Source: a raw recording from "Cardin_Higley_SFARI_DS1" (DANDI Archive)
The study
MeCP2 regulates gene expression; its loss causes Rett syndrome and its excess causes MECP2 duplication syndrome. The collection was made to compare large-scale neocortical activity in awake, head-fixed control, MeCP2 knock-down and MeCP2 overexpression mice.

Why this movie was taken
It is one recording of many, not chosen for its content: male mouse 113, CRISPR MeCP2 knock-down. Dorsal neocortex, both hemispheres from above; GCaMP brightens with pooled neural activity, and each pixel pools many cells. Left: fluorescence, fixed contrast, gamma 0.7. Right: dF/F against each pixel's mean in this clip, -1.8% (black) to +4.4% (white), so no change is dark grey. No stimulus is listed. Wheel speed is 0 cm/s in every 2 s bin; face movement ranges from 7 to 31 (0 and 100 = session's 1st and 99th percentiles). 200 frames, 0 to 59.7 s, each averaging three raw 10 Hz frames (0.3 s per frame). Spatial scale not recorded. Limits: every 4th image line used, then interpolated and smoothed; dim and noisy pixels damped. The authors corrected for blood flow, but changes along the midline and rear veins are likely residual blood signal; mottling is noise. Motion and bleaching were not corrected by the clip's makers. The view may be rotated or mirrored.

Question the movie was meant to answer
How does activity across the dorsal neocortex vary over space and time in this mouse, and how alike are the hemispheres?

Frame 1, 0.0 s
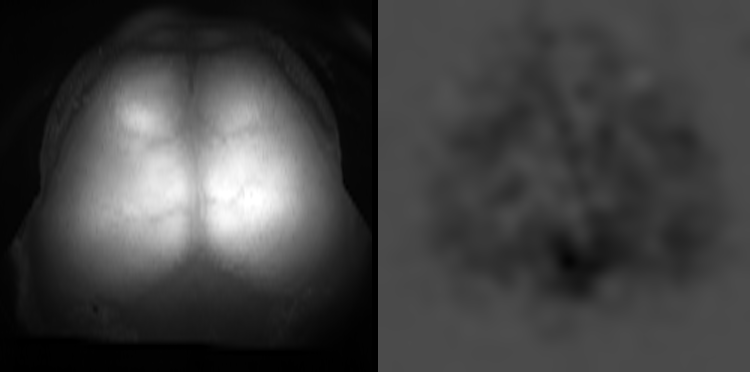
The dorsal neocortex is a sheet of excitatory and inhibitory neurons, driven by thalamus and by long-range cortical connections, with callosal axons coupling matching areas of the two hemispheres. When neurons fire, calcium enters and GCaMP brightens, so each pixel pools the spiking and synaptic activity of many cell bodies and processes. In awake mice, even without a stimulus, brainstem and basal forebrain neuromodulators shift this sheet between quiet and aroused states, and facial movement usually tracks those shifts. MeCP2 regulates gene expression in neurons, so its knock-down could alter synapses, inhibition and the coordination between areas; one recording without a control cannot show that. It can show how this cortex fluctuates while the mouse sits still, and how closely the hemispheres match.

The cortex now sits at or slightly below its average for the clip. Both hemispheres are weakly dimmed, most along their lateral and posterior parts, with no focal activation, which suggests a fairly quiet moment. The deepest dip lies at the rear midline, where the hemispheres diverge over the large venous sinuses, so it is probably residual blood signal. The uneven resting fluorescence, including the brighter frontal patch in one hemisphere, probably reflects indicator expression, illumination and overlying vessels rather than current activity.

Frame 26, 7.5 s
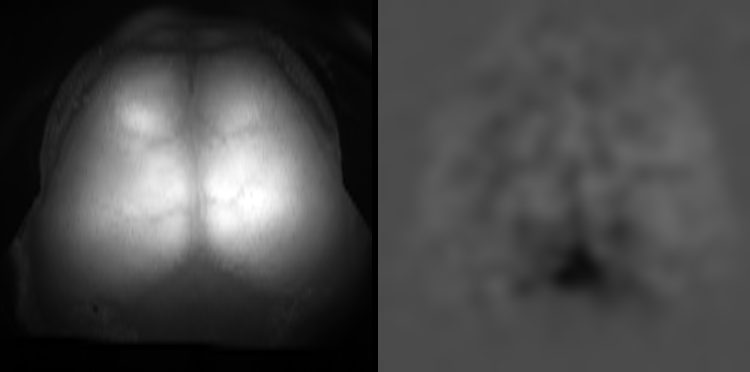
The cortex stays in low-amplitude spontaneous activity. Both hemispheres drift together between about 1% below average and slightly above it: they reach average near 3.0 s, dip most at 4.2 s, return to average by 4.8 s, dip again by 6.6 s and are faintly above average by 7.5 s. No area lights up in a sustained way, so with the mouse sitting still there is no sign of a strong arousal-driven wave. The shared swings would fit common thalamic or neuromodulatory drive, but they are so small that leftover blood signal could also explain them. The dimming at 0.0 s lies within this range, so it need not mark a distinct quiet state.

The largest change follows the veins. The rear sinus confluence sits at or near the display floor almost throughout, and the darkening spreads sideways and forward along the sinuses near 2.1, 4.2 and 6.6 s, in step with the cortical dips. More blood absorbs more light, so shifts in venous volume are likelier than repeated silencing of the neighbouring retrosplenial cortex, and they may deepen the wider cortical dips as well.

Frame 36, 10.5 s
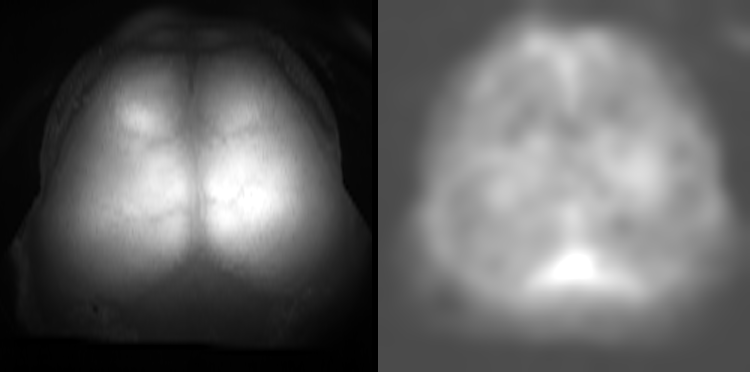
The cortex leaves its low-amplitude state and by 10.5 s nearly all of both hemispheres is active together, roughly 2% above average. This fits a brainstem or basal forebrain arousal signal accompanying a facial movement: the wheel is still, but face movement rises to 23 and then 29 in the two-second bins starting at 8 and 10 s, from 13 to 16 before. In other mice, acetylcholine and noradrenaline axons across dorsal cortex fire at such facial movements (PMC10238096). The strongest cortical patches are roughly mirrored, one in the central part of each hemisphere, probably near somatosensory or parietal cortex, as shared thalamic drive and callosal coupling would produce.

The rise was not gradual. The whole sheet dimmed at 8.1 s, then the posterior cortex of both hemispheres jumped to about 1% above average at 8.7 s, first more strongly in the hemisphere with the bright frontal patch, and faded by 9.6 s while frontal areas stayed near average. Because the rear sinus stayed below its flanks at 9.0 s, that bilateral pulse is probably neural.

The sinus swings from very dark at 8.4 s to the brightest spot at 10.5 s, supporting a venous origin. Residual blood signal may therefore inflate the global rise, whose glow extends past the cortical edge; movement alone can brighten even calcium-insensitive GFP in mouse cortex by about 1% (PMC12119086).

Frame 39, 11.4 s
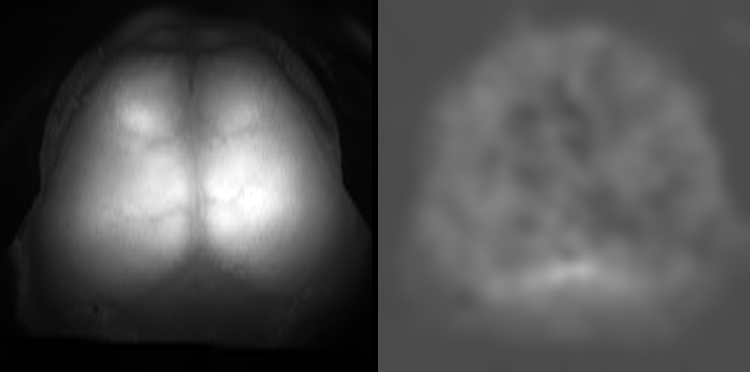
The cortex-wide event ends almost as a unit: both hemispheres fall from roughly 2% above average to slightly above it within 0.9 s. The drop slows as it goes, and GCaMP itself takes a few hundred milliseconds to dim after calcium is cleared, so the neurons probably stopped their extra firing near 10.5 s. Such a short event weakens the idea of a lasting arousal shift. A brief synchronous burst tied to a small facial movement fits better: face movement is raised in this two-second bin, although the bin is too coarse to show which came first.

The mirrored central patches lose their prominence by 10.8 s, so their stronger activity was brief. The hemispheres match in the overall decline but not in pace: from 10.8 to 11.4 s the posterior cortex of the hemisphere with the bright frontal patch stays about half a percent higher than its mirror area, and its lateral cortex somewhat higher too. That difference lasts about a second and covers several areas, so it is probably more than noise.

The rear sinus also fades but remains the brightest feature at 11.4 s, as expected if venous blood recovers more slowly than cortical firing.

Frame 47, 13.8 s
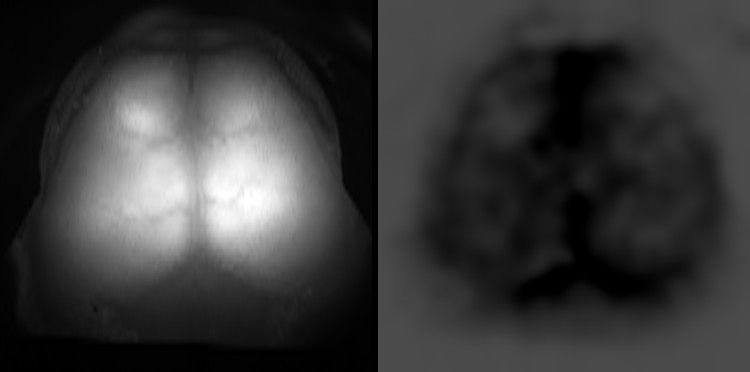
The cortex stays slightly above average until about 12.9 s, then both hemispheres dim together, reaching roughly 1% below average by 13.8 s. Synchronous withdrawal of excitatory drive could do this, but blood probably contributes much of it. By 13.5 s the transverse sinuses and the front of the sagittal sinus are already very dark while much of the cortex is still near average; the broad cortical dimming follows within 0.3 s. Active cortex typically draws in extra blood over the next one to several seconds, so imperfectly corrected hyperemia after the 10.5 s event is a reasonable guess; a movement-related shift in venous volume is another.

The hemispheres end this fall together but do not start it together: at 13.2 and 13.5 s the posterolateral cortex of the hemisphere without the bright frontal patch is already about half a percent below average while its mirror area is still slightly above. Earlier, at 12.3 s, paired posterior-medial patches dipped to about average, but they soon became faint and are not a clear neural event.

The rear sinus brightened again at 11.7 s, so my earlier idea of a simple slow venous recovery does not hold.

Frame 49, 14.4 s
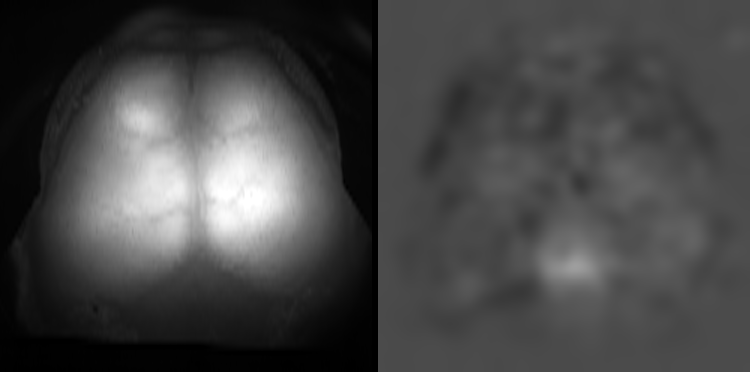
The cortex recovers from its dip almost as fast as it entered it. Both hemispheres rise together from roughly 1% below average to slightly below it by 14.1 s, and are near average by 14.4 s, with only weak mottling and no clear area of activation. Renewed shared excitatory drive could lift both sides like this, but the veins again change most. The anterior and posterior sagittal sinus pales first while the sinus confluence stays dark. Between 14.1 and 14.4 s the confluence then flips to the brightest spot, its glow reaching over the adjacent posterior-medial cortex.

A swing that abrupt is probably a shift in venous volume, since the vessels themselves stay in place, so the glow is not good evidence of retrosplenial firing. It also weakens my earlier guess of imperfectly corrected hyperemia, which typically builds and fades over seconds. The hemispheres match in the overall recovery; their finer differences are close to noise.

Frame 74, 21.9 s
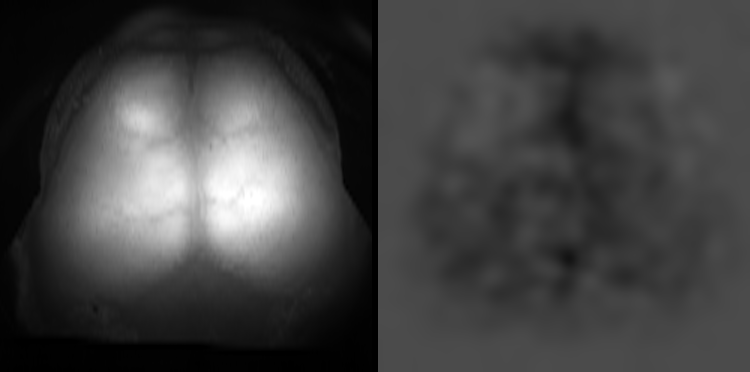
The cortex swings twice from near or above its average to below it, mostly with the veins. At 15.3 s both hemispheres are about 1% above average, with the sagittal and transverse sinuses tracing the brightest lines; by 16.5 s the sinuses are very dark and the cortex is nearly 1% below average. A second low follows at 20.4 s, again with very dark sinuses, so venous volume probably dominates. Swings lasting seconds fit slow vascular tone or posture.

At 18.0 s the posterior cortex of both hemispheres is modestly active while frontal areas stay near average and the sinus confluence is still dark. This resembles the pulse near 9.0 s and is probably neural, perhaps shared drive to visual and neighbouring areas. By 18.6 s the slight excess lies in anterolateral cortex on both sides instead, so the posterior activity was brief.

The hemispheres match least at 20.7 s: the one with the bright frontal patch dims more along its lateral and posterolateral cortex, while the other's lateral cortex stays nearer average. By 21.9 s both are slightly below average, without focal activity.

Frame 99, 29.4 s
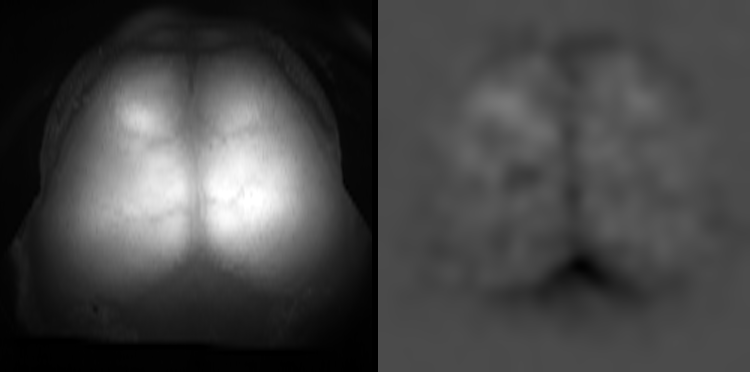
The posterior cortex of both hemispheres becomes modestly active again, at 23.1 s and from 24.3 to 24.6 s, while frontal areas stay near or slightly below average. At 23.1 s the sinus confluence is brightest, so blood may inflate the signal. By 24.6 s the confluence has fallen about 1% below average, yet the posterior cortex is about 0.8% above, so visual and neighbouring areas are probably firing, as I suggested near 9.0 and at 18.0 s. The match is imperfect only briefly: at 24.3 s the hemisphere without the bright frontal patch is stronger posteromedially, and within 0.3 s the two sides are level again.

Both sides dim at 24.9 s and are lowest near 25.5 s. At 27.0 s the rear sinus drops past the display floor and by 27.3 s the cortex is about 1.2% below average, most likely venous. It largely recovers by 28.2 s, then sinus and cortex dip together once more at 28.5 s.

At 29.4 s, roughly mirrored frontal patches, probably motor cortex, are weakly active while the midline and transverse sinuses are dark. Venous brightening therefore cannot easily explain them, but they are faint and only just emerging from the brief widespread rise at 29.1 s.

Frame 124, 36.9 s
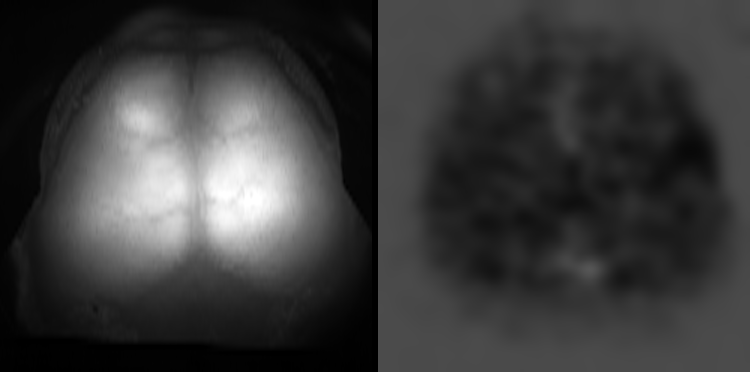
The cortex alternates between posterior and frontal activity before falling into a shared low. At 30.6 s frontal and anterolateral cortex dims on both sides while posteromedial cortex stays near average. At 30.9 s the posterior cortex of both hemispheres then rises to about 0.7% above average, and by 31.5 s to 1%. The sinus confluence is still at the display floor at the start, so venous brightening cannot explain this pulse and visual and neighbouring areas are probably firing.

Frontal cortex takes over later. At 33.6 s mirrored frontal patches, probably motor cortex, are about half a percent above average while posterior cortex beside the dark rear sinus is about 1% below. From 34.8 to 35.7 s frontal areas rise again on both sides, to about 1% at 35.4 s, with posterior cortex near average. Face movement in the bin starting at 34 s is the highest so far, so the frontal rise probably accompanies a facial movement. By 35.7 s the confluence brightens too and blood may inflate the signal.

By 36.9 s nearly all the cortex is roughly 1% below average while the confluence is near average and the front of the sagittal sinus only half as dim. Veins lag cortex here, so withdrawal of common excitatory drive is a reasonable guess, though blood within the tissue could still contribute.

The hemispheres match in these broad swings, but at 36.9 s the one without the bright frontal patch dims most along its lateral margin.

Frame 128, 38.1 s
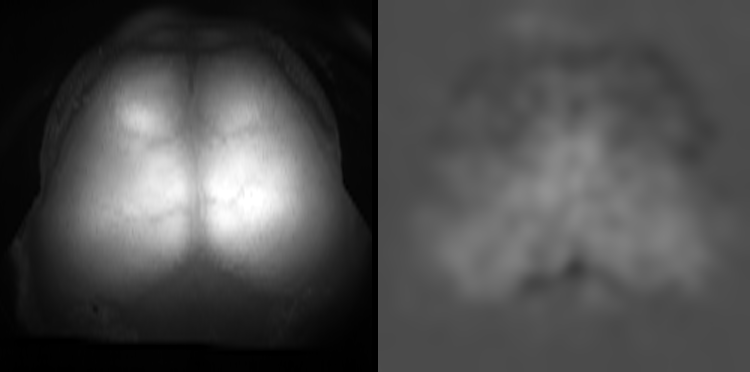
The cortex climbs out of the low state, and its posterior half becomes active. Both hemispheres are dimmest at 37.2 s; lateral and frontal areas then recover to near average by 37.8 s, while posteromedial cortex, probably including retrosplenial areas, stays low. Within the next 0.3 s this lagging region joins the posterior cortex on both sides at roughly 1% above average, as frontal areas stay near average.

The sinus confluence is no higher than average at 38.1 s and darker than its flanks, so this is probably neural, like the pulses near 9.0, 18.0, 24.6 and 30.9 s, perhaps from shared thalamic or cortical drive to visual and retrosplenial areas. It is closely mirrored but extends further forward along the midline, where the sagittal sinus is as bright as the cortex beside it and residual blood could contribute.

The separation of cortex from veins at 36.9 s was brief: the front of the sagittal sinus and the confluence had also dropped to roughly 1% below average by 37.2 s, so my case for withdrawn excitatory drive is weaker.

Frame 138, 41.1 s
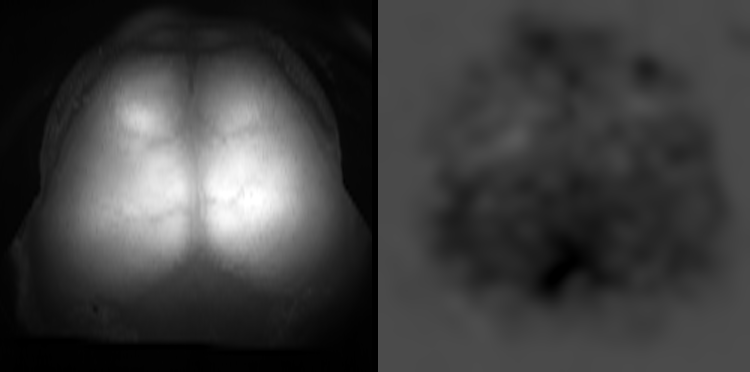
The posterior activity outlasts its first frame and then narrows, which strengthens the case that neurons drive it. At 38.7 s the posterior cortex is still raised in both hemispheres although the sinus confluence is near the display floor. By 39.0 s only posterior patches remain, strongest beside the midline in roughly mirrored positions, probably medial visual or retrosplenial cortex, while frontal areas sit below average. Shared thalamic drive or callosal coupling could hold the two sides together. Because the midline darkens while the flanking cortex stays active, the forward midline extension at 38.1 s was probably partly venous.

Veins then dominate. By 39.6 s the patches have largely faded as the transverse and anterior sagittal sinuses brighten, and by 39.9 s the frontal and lateral margins brighten too, suggesting a blood change. The hemisphere with the bright frontal patch dims posterolaterally first, at 40.5 s. By 41.1 s both are low, most posteriorly, with the rear sinus very dark, so reduced firing cannot be separated from blood.

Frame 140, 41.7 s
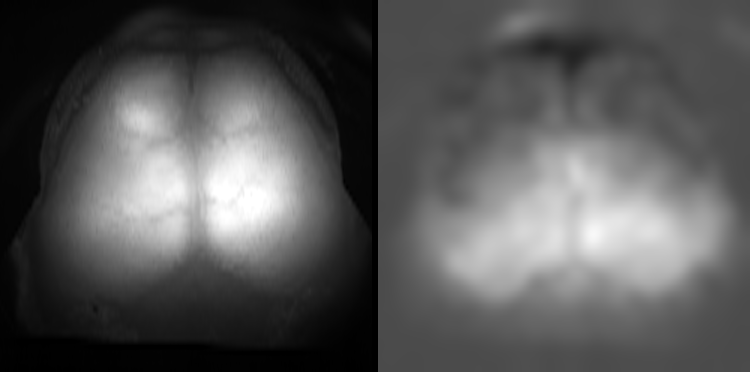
The posterior cortex of both hemispheres fires in the strongest event so far. The sheet first recovers to near average by 41.4 s without a clear focus. Within the next 0.3 s, posterior areas, probably visual and retrosplenial cortex with neighbouring parietal areas, rise to roughly 3–4% above average while frontal cortex stays near average. Such an abrupt, simultaneous onset suggests a synchronous burst from shared thalamic or cortical drive, with callosal axons helping to align the two sides.

The sinus confluence jumps too, to about 2% above average, but it stays dimmer than the cortex flanking it, as does the posterior sagittal sinus, so venous change cannot easily explain the core. A bright crescent ahead of the darkened frontal edge suggests a local vascular or tissue change there; the cortical vessels do not shift sideways with it, so displacement of the brain is an unlikely cause of the posterior glow.

The pattern is closely mirrored, but the hemisphere without the bright frontal patch is higher by a few tenths of a percent beside the midline and by about half a percent laterally. The forward midline spot may be residual blood.

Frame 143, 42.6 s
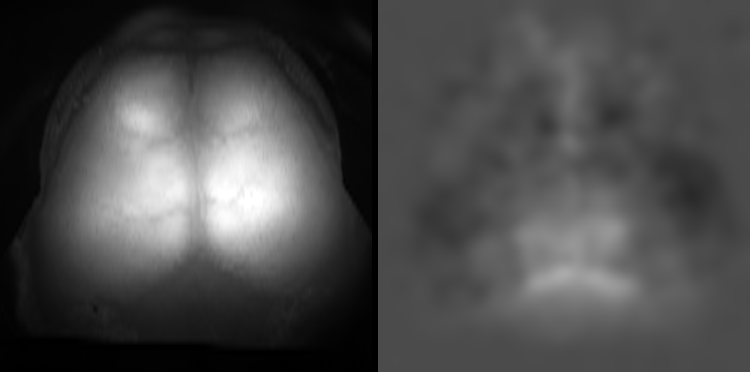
The posterior burst ends within about a second, and its neurons probably stopped their extra firing soon after 41.7 s. Medial posterior cortex stays near 3% above average at 42.0 s, then falls steeply to about 2% by 42.3 s and near 1% by 42.6 s; because GCaMP dims after calcium clears, the firing was briefer than this glow. The dark frontal edge had already halved by 42.0 s while posterior areas stayed bright, so whatever changed there does not explain the core.

The two sides do not let go together. At 42.0 s the posterolateral cortex of the hemisphere with the bright frontal patch has dropped to about 2%, while its mirror area is still near 3%, the largest difference between hemispheres so far; by 42.3 s much of this gap has closed. The burst therefore started together but lasted slightly longer on one side.

The activity withdraws from lateral areas first. By 42.6 s roughly mirrored patches remain beside the midline, probably in medial visual or retrosplenial cortex, a narrowing like that at 39.0 s. Here, however, the intervening sinus is no longer darker than its flanks and a bright arc follows the rear sinuses, so blood may contribute. The hemisphere without the bright frontal patch then dips slightly further below average laterally.

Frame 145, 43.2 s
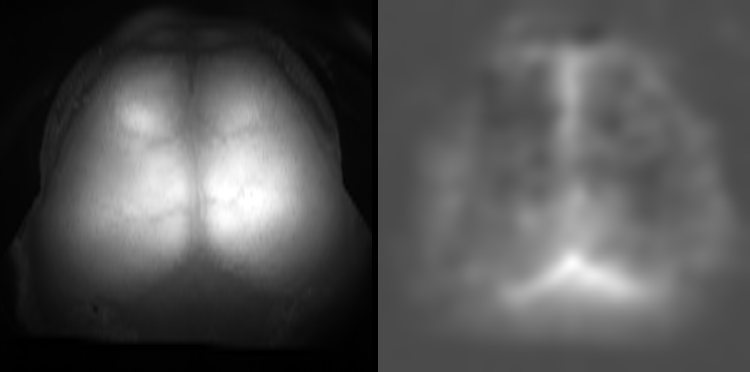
The posterior burst is nearly over, and the blood vessels now change more than the neurons. By 42.9 s the paired medial patches have faded to a little under 1% above average, with a faint strip beside the midline in the hemisphere without the bright frontal patch. That side outlasted the other in the burst, so a little residual activity is plausible, though the difference is close to noise.

Meanwhile the rear arc seen at 42.6 s sharpens along the sinuses, and by 43.2 s the confluence, transverse sinuses and sagittal sinus form one bright pattern, supporting a venous origin. The renewed posteromedial glow, about 1.6% above average on both sides, is centred on the brighter midline, so it is probably vascular rather than retrosplenial firing. The lateral margins brighten too, as near 40 s after the previous posterior event. Blood flow responding to the burst, imperfectly corrected, could link the two.

Elsewhere both hemispheres stay within about 1% of average, without a matched focus.

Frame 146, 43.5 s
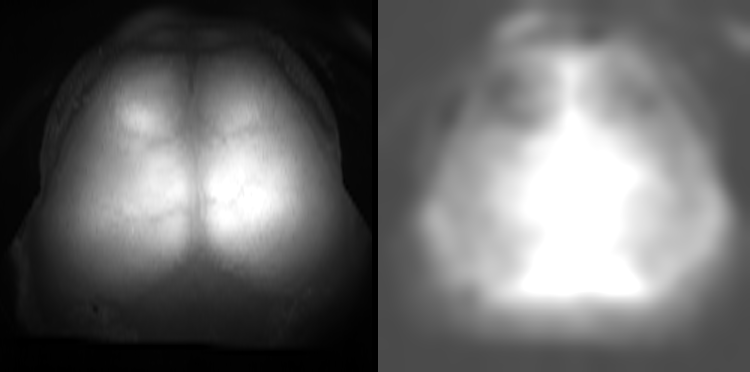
The medial cortex of both hemispheres abruptly enters the largest event so far, surpassing the burst at 41.7 s. Within 0.3 s, posterior and central areas beside the midline, probably retrosplenial, medial visual and parietal cortex, rise from roughly 0.5–1.5% to about the display ceiling of 4.4%. Lateral cortex rises less, to about 2.5%, and paired anterolateral frontal patches least, to between 1 and 1.5%, so hardly any cortex is left out. A synchronous burst from shared thalamic or cortical drive, aligned by callosal axons, is a reasonable reading, since the rise reaches far beyond the vessels and is too fast for typical activity-evoked blood flow.

Blood probably adds to it: the sinuses had already brightened at 43.2 s, and the signal now extends past the rear cortical edge and appears in patches off the cortex. The vessels stay in place, so sideways brain movement is unlikely. The posteromedial glow I called vascular at 43.2 s may partly have been the burst's onset. The hemispheres match closely in outline, but saturation hides which peaks higher and whether the sinus exceeds its flanks.

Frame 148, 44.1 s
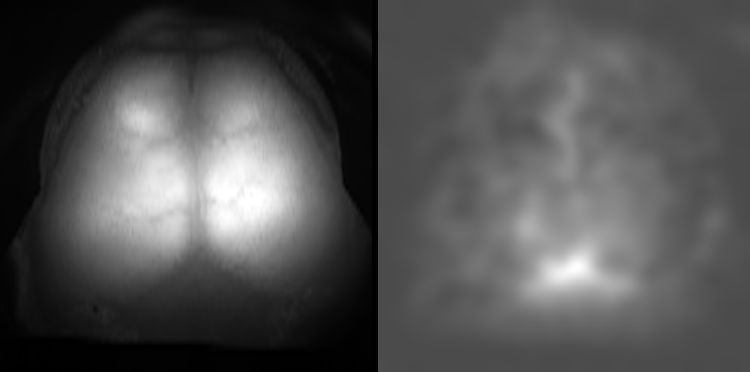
The large cortical event collapses within 0.6 s, and its timing suggests that neurons were only part of it. At 43.8 s posterior and central cortex is still roughly 3–4% above average on both sides, but the saturated core has shrunk onto the rear midline and sinus confluence. The sinus now exceeds its flanks, the comparison that saturation hid at 43.5 s. By 44.1 s most cortex is back within about 1% of average, and medial posterior cortex within 2%.

A synchronous burst that stopped near 43.5 s could explain part of this. But medial posterior cortex loses more than half its signal in the final 0.3 s, whereas after the 41.7 s burst it lost about a third in its fastest equal step; with the same indicator, that suggests something faster than GCaMP dimming took part. The patches off the cortex fade at the same moment, pointing to a blood or surrounding-tissue change rather than firing. I therefore gave too much weight to a neural burst at 43.5 s; its size is not a reliable measure of firing.

The hemispheres fall together. The confluence stays bright, probably venous, while a small posteromedial spot remains in the hemisphere with the bright frontal patch, without a clear mirror partner. It lay there already at 43.2 s, so it may be a vessel.

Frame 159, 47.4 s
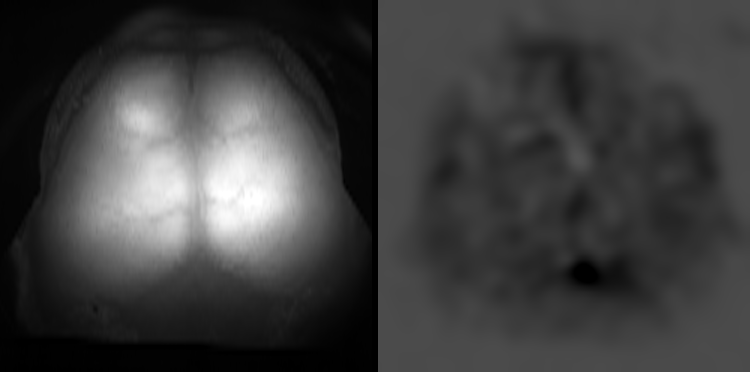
The cortex shows no new burst in this interval; blood dominates, and both hemispheres end in a brief shared dip. Most cortex is near average at 44.7 s, although posteromedial areas beside the bright confluence are still about 1% raised. By 45.3–45.6 s the sagittal and transverse sinuses brighten together with the frontal and lateral margins, while central cortex is raised least. Such a vein-and-rim pattern is hard to attribute to firing. It follows the posterior events, as near 40 and at 43.2 s, so a blood-flow response is possible, but extra blood should darken the signal unless the correction overshoots; the vessels do not move, so the cause stays open.

The pattern fades by 46.8 s. At 47.4 s both hemispheres are about half a percent below average, dimmest laterally, as the confluence falls abruptly from its raised level to near the display floor. Reduced excitatory drive could contribute but cannot be separated from blood. The hemispheres match broadly. The unpaired posteromedial spot from 43.2 and 44.1 s recurs faintly in the same place at 45.6 s, so it may be a surface vessel rather than local firing.

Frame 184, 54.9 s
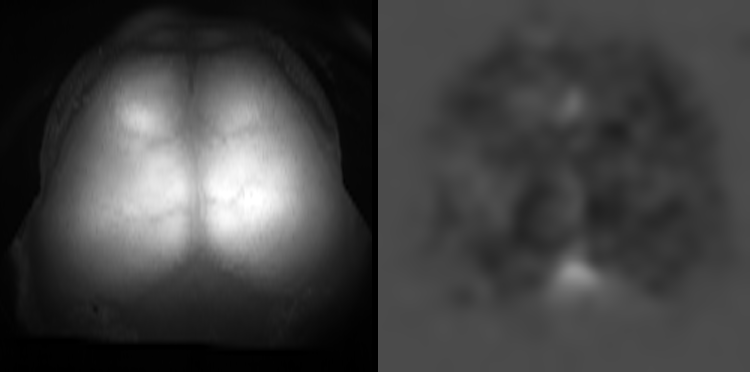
The frontal and posterior cortex act in opposition before both hemispheres end in a shared low, while the veins stay bright. After a brief slight rise at 51.0 s, mirrored anterolateral frontal patches, probably motor cortex, dim at 52.5 s to about half a percent or more below average while posterior cortex is mildly raised.

The pattern then reverses. Frontal cortex rises on both sides at 53.4 s, and at 54.0 s mirrored frontal bands are about 0.8% above average while posteromedial cortex is about 0.8% below. At 54.3 s the frontal bands remain as the posterior recovers. The bands exceed the sagittal sinus between them and lie away from the large veins, so coordinated frontal firing with reduced posterior drive is a plausible reading. Face movement is at its lowest so far in these bins, unlike the frontal rise near 35 s, so a facial movement is an unlikely trigger.

By 54.6–54.9 s both regions are about half a percent below average. The sinus confluence, bright by 48.0 s, stays raised at every moment since. A cortical low beside a bright confluence makes withdrawal of shared excitatory drive plausible, although tissue blood could contribute. The hemispheres match in these changes; at 54.9 s the one with the bright frontal patch is slightly less dim laterally, close to noise.

